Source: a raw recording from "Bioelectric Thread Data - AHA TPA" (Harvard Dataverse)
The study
The authors make bioelectric threads, fibrin threads seeded with human iPSC-derived cardiomyocytes (WTC-GCaMP6f line), meant to carry excitation between pieces of heart tissue. The collection tests them in culture and as sutures in a perfused rat heart.

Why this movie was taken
It is one of repeated, non-independent trials on a single preparation, day 2 of coupling: two linear engineered heart tissues (upright bars) bridged by one thread (crossbar). The left tissue is stimulated electrically at 1.5 Hz: 12 trigger pulses, the first at 0.29 s, then every 0.667 s; a pulse does not imply a response. Left panel: raw fluorescence, grey (voltage dye di-4-ANEPPS, per the data dictionary; gamma 0.7). Right panel: -dF/F, 0-5%, black-purple-orange-pale yellow; bright means depolarised. There are 409 frames of 20 ms, each averaged from 1 ms frames, covering 0-8.18 s, the whole recording. Change is against a running 2 s resting baseline, lightly smoothed and damped in dim areas, with fixed contrast. Scale is unknown. Motion is not corrected, so flicker at edges and texture can be movement; glow beside tissue can be scattered light. Use of a contraction blocker is not recorded.

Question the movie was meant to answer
When and where do the two tissues and the thread depolarise during pacing of the left tissue, and how does this relate to the pulses?

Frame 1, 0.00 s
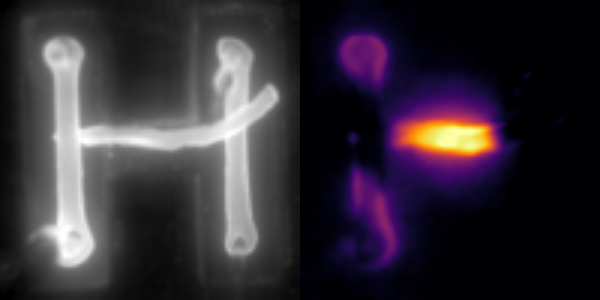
Three pieces of engineered human heart muscle form this circuit: two linear tissues and a fibrin thread whose iPSC-derived cardiomyocytes bridge them, its free end extending past the right tissue. In connected cardiomyocytes, sodium and calcium currents depolarise each membrane, and gap junctions pass current to neighbours, so excitation spreads as a wave and then repolarises. Immature iPSC cardiomyocytes can also fire without a stimulus. Pacing the left tissue asks whether, after two days of contact, its excitation crosses into the thread and on into the right tissue. A fixed delay after each pulse would favour conduction, while independent timing would suggest separate pacemakers.

The system is not at rest, although the first recorded pulse is still 0.29 s away. Much of the thread between the tissues gives a strong depolarisation signal, weaker toward the left tissue and ending abruptly short of the right one, which stays dark. The left tissue shows only a weak signal toward its two ends. The thread is probably firing spontaneously or still in the plateau of an earlier beat; one frame cannot tell where that beat began. The sharp boundary could mark a wavefront, a conduction block or poorly responding cells, and movement could also shape it.

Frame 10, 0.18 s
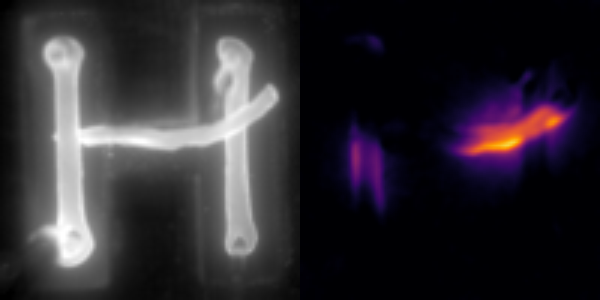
The thread is conducting a wave away from the left tissue and toward its own free end. Over about 0.16 s the depolarised front moves up to the right tissue, crosses over it and reaches near the thread's tip, while the cells nearer the left tissue repolarise first. This shows that the sharp boundary noted earlier was mainly a moving wavefront, not a fixed block. Cells just behind that boundary stay depolarised for most of the interval, consistent with a long cardiac plateau. The front slows a little on the crossing, perhaps because the junction draws current, though movement could also do this.

The right tissue has not yet fired along its length. The left tissue is also active: its upper end finishes repolarising from one beat while a second wave climbs the lower arm toward the thread junction, strongest along the two flanks, and the lower end recovers behind it. All of this precedes the first recorded pulse. The left tissue was therefore already beating, spontaneously or from earlier pacing, and the thread's wave may have begun there.

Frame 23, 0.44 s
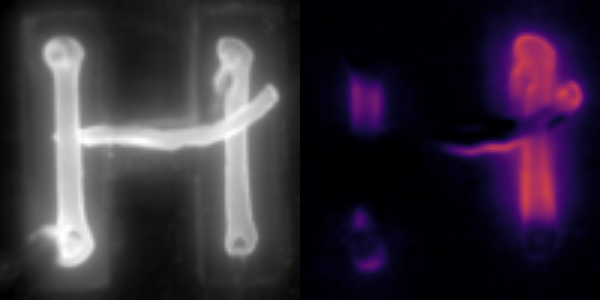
The right tissue has now been captured by the thread's wave. It first depolarises where the thread crosses it, between 0.26 and 0.32 s, then two fronts run apart along the tissue, filling the upper end and most of the lower arm by 0.44 s. Transmission was delayed by roughly 0.1 s after the thread's front crossed. Such a delay fits a weak junction, where a slender thread must charge a larger mass of coupled cells through few young gap junctions; that cause is inferred.

The thread's tip depolarises last and then fades, while its cells over the crossing have largely repolarised. The thin stripe persisting on its lower edge is probably contraction.

The 0.29 s pulse nearly coincides with capture, but the thread wave came earlier and the spread starts at the crossing, so the pulse is an unlikely cause. In the left tissue, the climbing wave reaches the thread junction at about 0.22 s and moves on into the upper arm, while the thread's attached end, already repolarised, has not fired again. A weak signal appears at the lower end from about 0.36-0.40 s, perhaps a response to the pulse, or movement.

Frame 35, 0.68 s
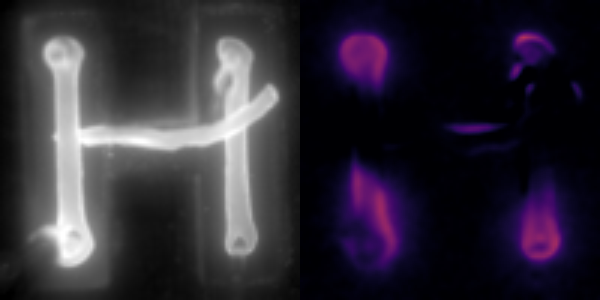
The right tissue completes its beat, with repolarisation following the order of activation. The downward wave reaches the lower end by about 0.52 s. Cells beside the crossing, which fired first, begin to recover around then and are largely dark by 0.64 s; at 0.68 s only the two ends stay depolarised, the lower more strongly. Cells near the crossing therefore stay depolarised for roughly 0.3 s, consistent with calcium current sustaining a plateau until potassium currents end it.

The left tissue carries two weaker, slower signals. One is the wave that passed the thread junction: it leaves the upper arm and fills the upper end by 0.60-0.64 s, and the thread has not answered it. The other moves from the lower end toward the thread as that end fades. The 0.29 s pulse may have started the latter, but origin and capture remain unproven.

The thread has recovered; its thin edge signals, switching sides, probably reflect movement. No pulse falls in this interval.

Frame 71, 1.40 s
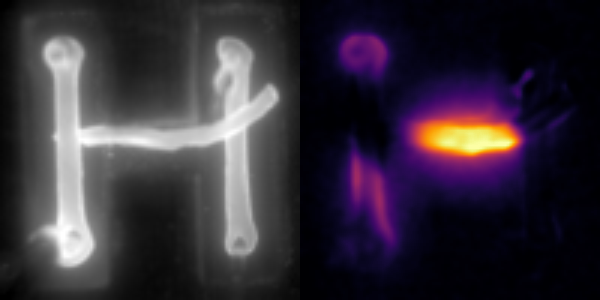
The left tissue now excites the thread. The wave seen leaving its lower end climbs slowly, reaches the thread junction by about 0.92–1.04 s and continues to the upper end by 1.28 s. As it passes, the thread's attached end fires, between 1.04 and 1.16 s, and the front then runs to just short of the right tissue by 1.40 s while the cells behind it begin to repolarise. The right tissue has not yet fired. This order supports conduction across the junction, though an independent thread beat at that moment is not excluded.

A second wave appears faintly at the left tissue's lower end at 1.04 s, about 0.1 s after the 0.957 s pulse, and ascends. The similar delay after 0.29 s makes capture there likely. Each wave needs about 0.9 s to cross, so successive waves overlap.

The thread last held this phase near 0.00 s, roughly two pulse intervals ago, and did not fire in between. This suggests 2:1 transmission, perhaps because weak coupling or slow recovery blocks alternate waves.

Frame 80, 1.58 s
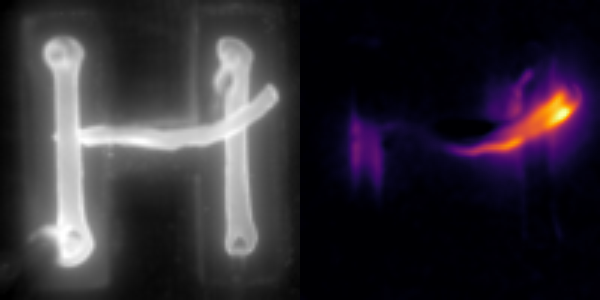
The thread carries its second wave over the right tissue to its free end, still without capturing that tissue. The front slows by about a quarter on the crossing, between about 1.43 and 1.50 s, then regains its speed and fills the tip by about 1.58 s. A dip at that place fits cells of the right tissue drawing current from the thread, while the free end beyond has no such side load; this cause is inferred. The middle of the thread repolarises behind the front. Its lingering lower stripe, paired with a dark upper edge, is probably contraction.

The right tissue shows only faint edge and side signals. Last time it fired after a similar wait, so this silence does not yet mean failure.

The left tissue's upper end recovers as its earlier wave finishes. The next wave, probably started by the 0.957 s pulse, reaches the thread junction by 1.52-1.58 s while the lower end repolarises. The thread's attached end has not fired again, but for the previous wave it lagged this arrival by about 0.2 s, so 2:1 transmission remains untested. No pulse falls here.

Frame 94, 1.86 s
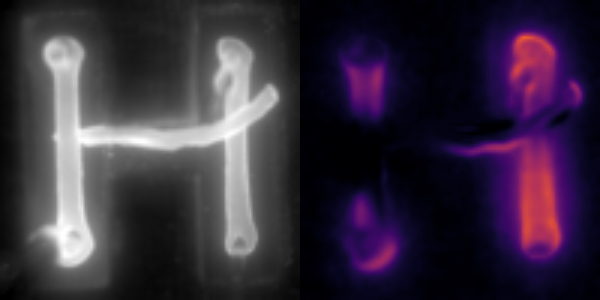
The thread captures the right tissue a second time. Cells beside the crossing depolarise between 1.62 and 1.68 s, again about 0.1 s after the thread's front passed over. Fronts then run both ways, reaching the upper end by about 1.76–1.82 s and the lower by 1.86 s, while cells near the crossing start to recover. The thread's crossing and tip repolarise; its lower stripe is still probably contraction.

This beat follows the last by about 1.35 s, near two pulse intervals. Capture again nearly coincides with a pulse (1.623 s), but the 0.957 s pulse gave no right-tissue beat, so a relayed wave fits better than direct stimulation.

In the left tissue, the wave passes the junction and nears the upper end, yet the thread's attached end shows only faint glow and does not fire. That strengthens the case for 2:1 transmission, through weak coupling or incomplete recovery. The lower end lights from about 1.72 s, a third response roughly 0.1 s after a pulse.

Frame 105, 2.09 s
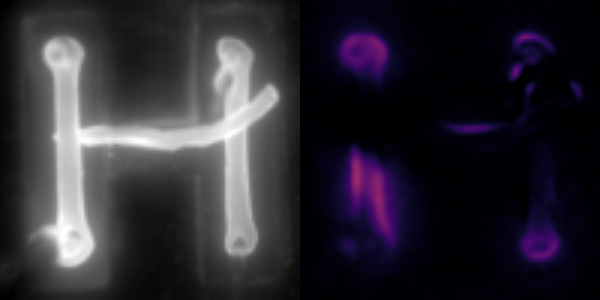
The right tissue ends its second beat, repolarising in the order in which it fired. Cells beside the crossing recover first, by about 1.94-1.96 s, and recovery then runs down the lower arm until only its end stays weakly depolarised at 2.09 s. Cells near the crossing again hold their plateau for roughly 0.3 s, so this beat closely repeats the first. The rim left at the upper end may be partly movement.

In the left tissue, the wave that probably began with the 0.957 s pulse fills the upper end by 1.94-2.00 s and starts to fade without the thread having fired. That wave was therefore not relayed, the clearest support yet for 2:1 transmission. The third wave leaves the lower end, which repolarises, and climbs to just below the thread junction, where it will test whether the thread now responds.

The thread stays at rest. Its edge signal switches from the lower to the upper side, probably as it relaxes after contraction. No pulse falls here.

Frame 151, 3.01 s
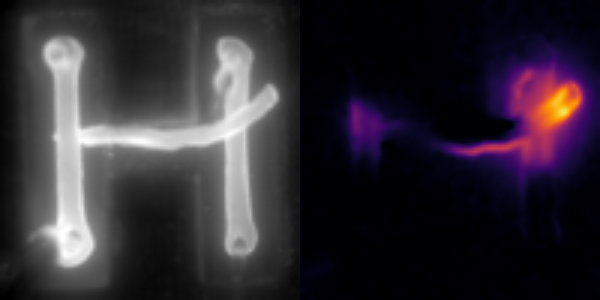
The thread answers the left tissue's third wave, as 2:1 transmission predicts. That wave, probably launched by the 1.623 s pulse, lies across the thread junction at 2.39 s while the thread is still silent; the attached end then fires by 2.55 s. This lag again suggests weakly coupled thread cells charging slowly to threshold. The front nears the right tissue by 2.71 s, enters the crossing by 2.85 s and fills the tip by 3.01 s, as cells behind it repolarise. The remaining lower stripe is probably contraction.

The right tissue is captured a third time, depolarising on both sides of the crossing between 2.85 and 3.01 s. Both thread and right tissue repeat after roughly 1.35 s, about two pulse intervals. The repeated order favours relay, although a thread pacemaker with a similar period remains possible.

The left tissue's lower end has responded to the 2.290 s pulse by 2.55 s, and this fourth wave now reaches the junction. The attached end shows only faint glow, so whether it blocks is untested.

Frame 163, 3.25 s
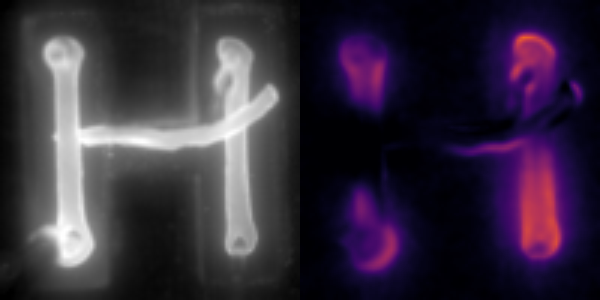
The right tissue conducts its third captured beat outward from the thread crossing. Its upward front fills the upper end by about 3.13-3.17 s, and the steadier downward front reaches the lower end by 3.21-3.25 s, as cells beside the crossing begin to recover. The thread repolarises from the crossing toward its tip, leaving only a rim there; the lower stripe is still probably contraction.

In the left tissue, the fourth wave leaves the junction and enters the upper end by 3.21-3.25 s, yet the thread's attached end stays silent well beyond its earlier lag. This second failure, after a relayed third wave, supports sustained 2:1 transmission. The lower end lights from 3.05-3.09 s, a fifth response about 0.1 s after the 2.957 s pulse.

The right tissue's downward front travels roughly twice as fast as the left tissue's wave. Firing half as often may let its sodium channels recover more fully, though better cell alignment or coupling could also explain this.

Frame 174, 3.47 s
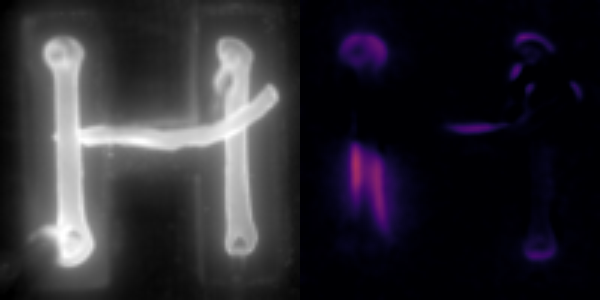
The right tissue finishes its third beat, with recovery again following activation. Repolarisation starts beside the crossing, runs down the lower arm from about 3.29 to 3.43 s and leaves only a faint signal at the lower end by 3.47 s. It sweeps the arm in roughly the 0.2 s the depolarising front took, so plateau duration is probably fairly uniform, about 0.25-0.3 s. The rim lingering at the upper end may again be partly movement.

In the left tissue, the fourth wave fills the upper end by about 3.33 s and then fades there without the thread having fired, which completes the second unrelayed wave. The fifth wave climbs to just below the junction as the lower end behind it repolarises, about where the third wave stood two pulse intervals earlier. Sustained 2:1 transmission therefore predicts that the thread will answer this one.

The thread stays at rest; its edge signal moves from the lower to the upper side, probably as it relaxes. No pulse falls here.

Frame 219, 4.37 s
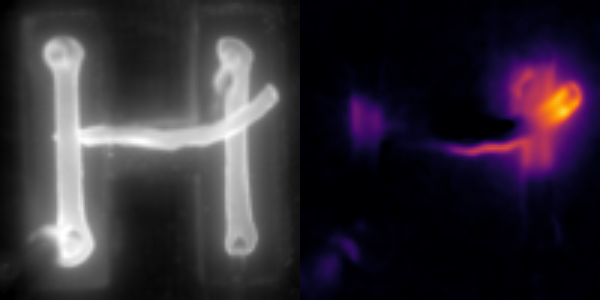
The thread relays the left tissue's fifth wave, as 2:1 transmission predicted. That wave, probably launched by the 2.957 s pulse, lies across the junction from 3.61 to 3.77 s. A small spot then brightens where the thread attaches, and the thread's near half is strongly depolarised by 3.93 s. Starting at the contact point, after the usual lag, favours relay over a pacemaker elsewhere in the thread, though one at the attached end is not excluded.

The front nears the right tissue by 4.07 s, is over the crossing by 4.21 s and reaches the tip by 4.37 s, while cells behind repolarise. The right tissue is captured a fourth time between 4.21 and 4.37 s, on both sides of the crossing, about 1.35 s after its last beat. The 4.290 s pulse falls in this window, but the 3.623 s pulse evoked no right-tissue beat.

The left tissue's lower end responds to the 3.623 s pulse by 3.77 s. This sixth wave now sits at the junction; the pattern predicts it will fail to cross.

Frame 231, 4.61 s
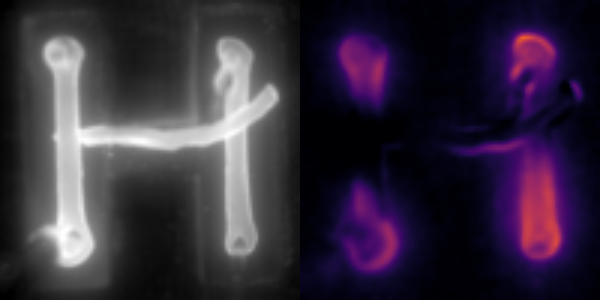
The sixth left-tissue wave passes the thread without exciting it, as predicted. It leaves the junction and fills most of the upper end by 4.57-4.61 s, while the thread's attached end stays dark. Waves two, four and six have now failed while three and five were relayed, so 2:1 transmission is stable. Why alternate waves block remains unsettled: weak coupling and slow recovery of the thread cells both fit.

The right tissue conducts its fourth captured beat. The upward front reaches the upper end by 4.45-4.49 s; the downward one advances at a nearly constant rate to the lower end by about 4.57 s, suggesting fairly even coupling along that arm. Cells beside the crossing are already recovering.

The thread's tip repolarises, leaving a rim. Its lower stripe and dark upper edge fade together well after the cells there should have repolarised, which fits relaxation following contraction.

The left tissue's lower end lights from about 4.41 s, a seventh response roughly 0.1 s after the 4.290 s pulse. The pattern predicts that this wave will cross.

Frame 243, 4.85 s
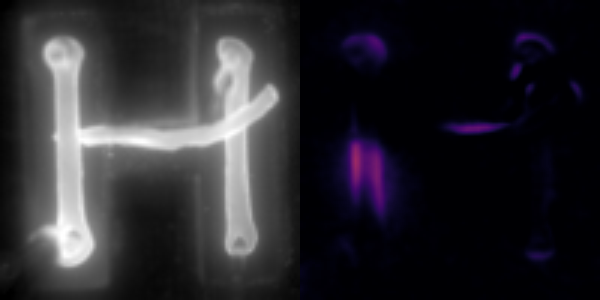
The right tissue ends its fourth captured beat as repolarisation sweeps away from the thread crossing. The lower arm recovers progressively from 4.61 to 4.81 s, leaving only a faint rim at its end by 4.85 s. The same order as in the three earlier beats, over roughly the 0.2 s that activation took, again suggests similar plateau lengths along the arm.

In the left tissue, the sixth wave fills the upper end by 4.65-4.69 s and then fades, completing a third unrelayed wave. The seventh climbs the lower arm toward the thread junction at a fairly even pace, about half the speed seen in the right tissue's lower arm. The cells behind it repolarise as it goes, so a short depolarised band travels up the tissue, brightest along its two flanks. Its even pace suggests that coupling and excitability vary little along this arm.

The thread stays at rest, its edge signal again moving from lower to upper side, probably as it relaxes. No pulse falls here. If 2:1 transmission holds, the thread should fire at about 5.1-5.2 s.

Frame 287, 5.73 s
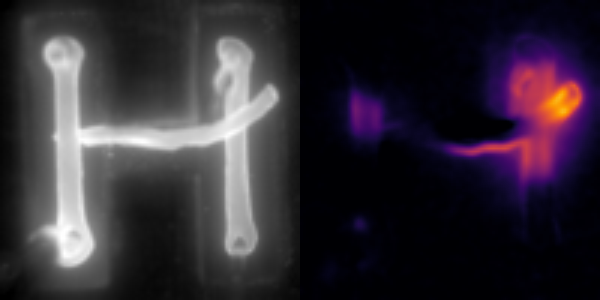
The thread relays the left tissue's seventh wave, as 2:1 transmission predicted. That wave, probably launched by the 4.290 s pulse, lies at the junction at 4.99 s, and by 5.15 s the thread is firing in a small spot at its attachment. Starting again at the contact point supports relay. The thread's front nears the right tissue by 5.43 s and reaches the tip by about 5.59 s as the cells behind repolarise; the lower stripe is probably contraction. The right tissue is captured a fifth time, clearly depolarised on both sides of the crossing by 5.73 s.

The left tissue's lower end responds to the 4.957 s pulse by 5.15 s, and this eighth wave crosses the junction at 5.59–5.73 s. The thread's attached end has looked repolarised since about 5.43 s, yet shows only faint glow. If the wave fails, as predicted, refractoriness may outlast visible repolarisation, perhaps through slow sodium-channel recovery, with weak coupling making excitation harder still. A faint lower-end spot at 5.73 s may begin a ninth response.

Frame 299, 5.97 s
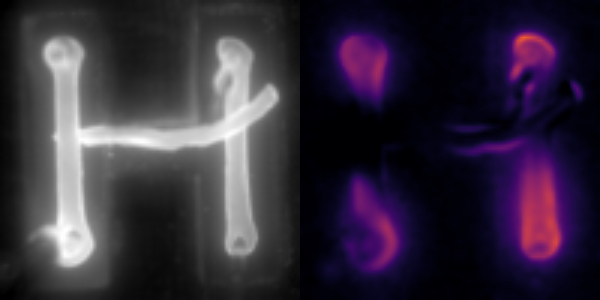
The left tissue's eighth wave has passed the thread without exciting it, as predicted. Its front climbs the upper arm steadily through this interval and fills most of the upper end by 5.93-5.97 s, while the thread's attached end stays dark. Waves two, four, six and eight have now all failed. The wave keeps its pace beyond the junction, so the failure lies in passing excitation to the thread, not in a weakening of the left tissue's own wave.

The right tissue conducts its fifth captured beat, with fronts reaching the upper end by 5.81-5.85 s and the lower by about 5.89 s. Cells beside the crossing then recover first, and the thread repolarises toward its tip. Its lower stripe and dark upper edge fade together, which fits relaxation.

The left tissue's lower end confirms a ninth response, about 0.1 s after the 5.623 s pulse. Two patches light early and spread along one flank, perhaps because excitation runs around the end's loop. This wave should cross to the thread near 6.5 s.

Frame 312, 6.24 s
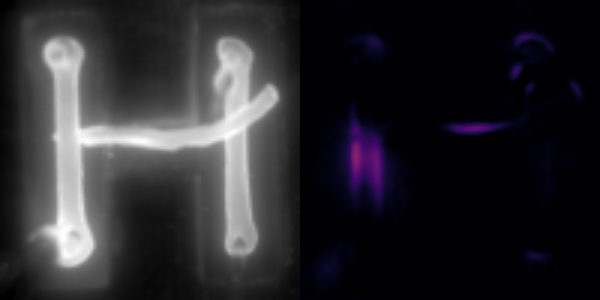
The right tissue finishes its fifth captured beat, with recovery again spreading away from the thread crossing. The lower arm repolarises progressively from 5.97 to 6.16 s, leaving only a faint rim at its end. Those end cells fired by about 5.89 s, so their plateau lasts about 0.25 s, slightly shorter than the 0.28 s of cells nearer the crossing.

In the left tissue, the eighth wave fades from the upper end by 6.20-6.24 s with the thread still silent, completing a fourth unrelayed wave. The ninth leaves the lower end and climbs to the thread junction without clear slowing. Repolarisation runs up behind it a little faster than the front, so the depolarised band shortens. Plateaus therefore seem briefer toward the junction, perhaps because resting thread cells there draw off current. The signal is strongest along both flanks, perhaps where cells are denser, though movement could add to it.

The thread rests; its edge signal moves to the upper side, probably as it relaxes. No pulse falls here. Stable 2:1 transmission still predicts firing near 6.5 s.

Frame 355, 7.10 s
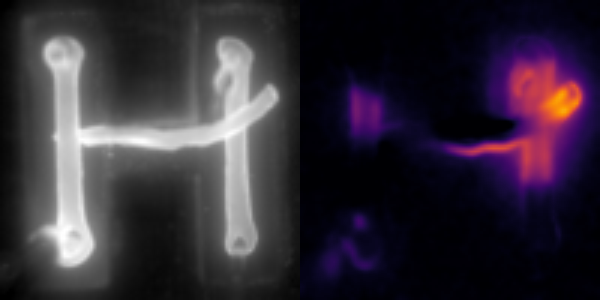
The thread relays the left tissue's ninth wave, as 2:1 transmission predicted. That wave, probably launched by the 5.623 s pulse, reaches the junction at about 6.25 s and straddles it at 6.38 s. The thread's attached end fires in a small spot at about 6.49 s, although most of the wave has by then moved into the upper arm. The thread cells therefore seem to need much of the left tissue's plateau to reach threshold, as expected of weak coupling. This lag, about 0.24 s, is longer than the 0.20 s of the first relayed wave, so the safety margin may be shrinking. A dot opposite the attachment lights just after it and stays lit while the cells around it rest, so a thread stub there probably fires too.

The thread's front stands just short of the right tissue at 6.82 s and is near the tip by 6.96 s. The right tissue is captured a sixth time, clearly depolarised on both sides of the crossing by 7.10 s. The thread's lower stripe and dark upper edge are probably contraction.

The left tissue's tenth wave, following the 6.290 s pulse, now passes the junction with the attached end unfired; the pattern predicts failure. Its lower end has begun an eleventh response after the 6.957 s pulse.

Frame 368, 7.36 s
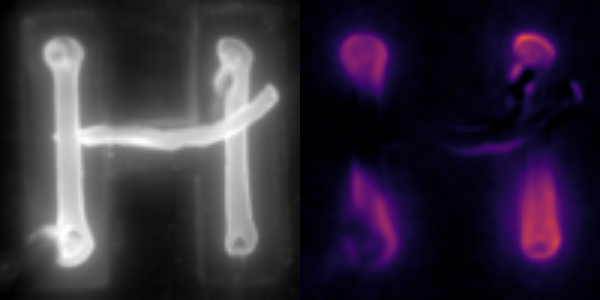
The tenth left-tissue wave fails to excite the thread, as predicted. Its front climbs the upper arm at a steady pace and fills most of the upper end by 7.28 s, while the thread's attached end stays dark. All five even-numbered waves have now failed. They moved through the left tissue at the same speed as the relayed waves, so a weaker or slower wave in the left tissue does not obviously explain which ones fail; incomplete recovery of the thread cells could.

The right tissue conducts its sixth captured beat. The upward front fills the upper end by 7.18 s, and the downward one sweeps steadily to the lower end by about 7.28 s. Cells beside the crossing are then recovering, largely repolarised by 7.36 s. The thread's tip repolarises, while its lower stripe and dark upper edge fade together, probably as it relaxes.

The eleventh left-tissue wave spreads around the lower end and up the flank facing the thread, supporting excitation around that loop. Stable 2:1 transmission predicts a thread response near 7.85 s.

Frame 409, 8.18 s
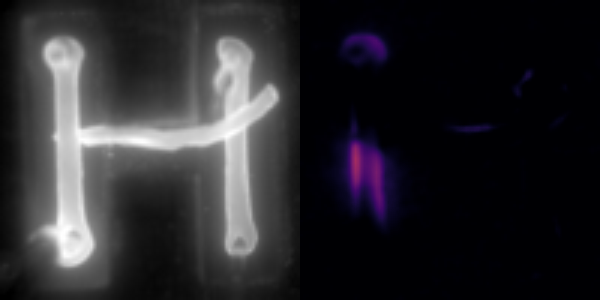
The left tissue's eleventh wave fails to excite the thread, breaking the 2:1 pattern. It lies across the junction at 7.64 s and moves into the upper arm by 7.78 s, yet the thread's attached end shows only faint glow and stays silent through 8.18 s, well past the predicted 7.85 s. My earlier description of 2:1 transmission as stable was therefore too strong.

These thread cells had rested for about 1.1 s, as long as before the relayed waves, so refractoriness from their own last beat is an unlikely sole cause. The delay at this junction had lengthened from about 0.20 to 0.24 s over the five relayed waves before this failure. In heart block, such a sequence, 2:1 conduction with growing delay and then a further dropped beat, is called alternating Wenckebach periods (PMC6393571). A marginal junction losing its safety margin fits. A thread pacemaker of similar period would also have missed its beat.

The right tissue finishes its sixth beat by about 7.64 s, then rests. The thread's upper-edge stripe persists, fainter, without a new beat, supporting a relaxation effect.

The left tissue still responds to the final 7.623 s pulse. Its twelfth wave has climbed to just below the junction as recording ends, its transmission untested.

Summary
Cardiomyocytes in this circuit pass excitation from cell to cell: left tissue, thread, then right tissue. The thread and right tissue were already finishing a beat of unproven origin when recording began (0.00-0.64 s), and the left tissue was already carrying waves about 0.67 s apart, one of which passed the thread junction unanswered at about 0.22 s. The left tissue's lower end then depolarised about 0.1 s after each pulse, and each wave climbed slowly and steadily, taking about 0.9 s to cross, so successive waves overlapped. Waves one, three, five, seven and nine were followed by firing of the thread at its attachment (about 1.09, 2.44, 3.79, 5.14 and 6.49 s), with a lag after the wave's arrival that grew from about 0.20 to 0.24 s. Each thread wave crossed the right tissue to the free end, and the right tissue fired outward from the crossing about 0.1 s after the front passed over, most clearly at 1.62-1.68 s. Even-numbered waves two to ten passed without exciting the thread. Wave eleven also failed, although the thread had rested for over a second. Wave twelve was still below the junction at 8.18 s. Transmission was therefore 2:1 until it lapsed, as expected of a marginal junction.

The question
The movie answers this partly. The left tissue follows the pulses 1:1. Through wave nine, the thread fires about 0.80 s after alternate pulses at first and about 0.87 s by the last, and the right tissue about 1.3-1.4 s after them. Right-tissue beats thus fall close to a later pulse, but intervening pulses evoke none, which argues against direct stimulation. The frames at 1.58 s (thread active, right tissue not yet captured) and 5.73 s (right tissue active around the crossing, wave eight at the left junction unanswered) show the order; 8.18 s shows the late silence. Relay is well supported by order and repeated lag. This recording alone cannot exclude a thread pacemaker near the attachment. In an unpaced recording from the same set, apparently of the same preparation, the thread fired only after a left-tissue wave reached it, for all eight waves and never alone during pauses of over two seconds, which makes a pacemaker unlikely. There is no uncoupled control.

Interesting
1. The thread missed wave eleven after a rest as long as those before relayed waves, and after its lag had lengthened. This resembles alternating Wenckebach periods in heart block, where 2:1 conduction with growing delay ends in a further dropped beat (PMC6393571) (moderately sure; seen once). Two repeat trials also showed 2:1 transmission with lengthening lag, but there the thread answered wave eleven, so the junction seems close to its limit. Longer recordings at several pacing rates, with electrodes and connexin-43 staining at the attachment, would test whether falling excitability or falling current is responsible.

2. The thread's front slows by about a quarter at the crossing and then regains speed, and the right tissue fires about 0.1 s later. Current drain into a larger cell mass through few gap junctions could explain both; in heart muscle generally, a source too small for its load delays or blocks conduction (PMC4217357) (moderately sure; the delay recurs, but movement and glow may affect the apparent slowing). Testing delay over days of coupling, with a contraction blocker and partial gap-junction block, would help.

3. The left tissue conducts about half as fast as the right tissue's lower arm while beating twice as often. In the unpaced recording, after longer rests, the left tissue conducted about 1.5 times faster than here and closer to the right tissue, so incomplete recovery at the faster rate is probably a main cause, with alignment or coupling differences still possible. Pacing both tissues separately at matched rates, then comparing alignment and connexins, would separate these.

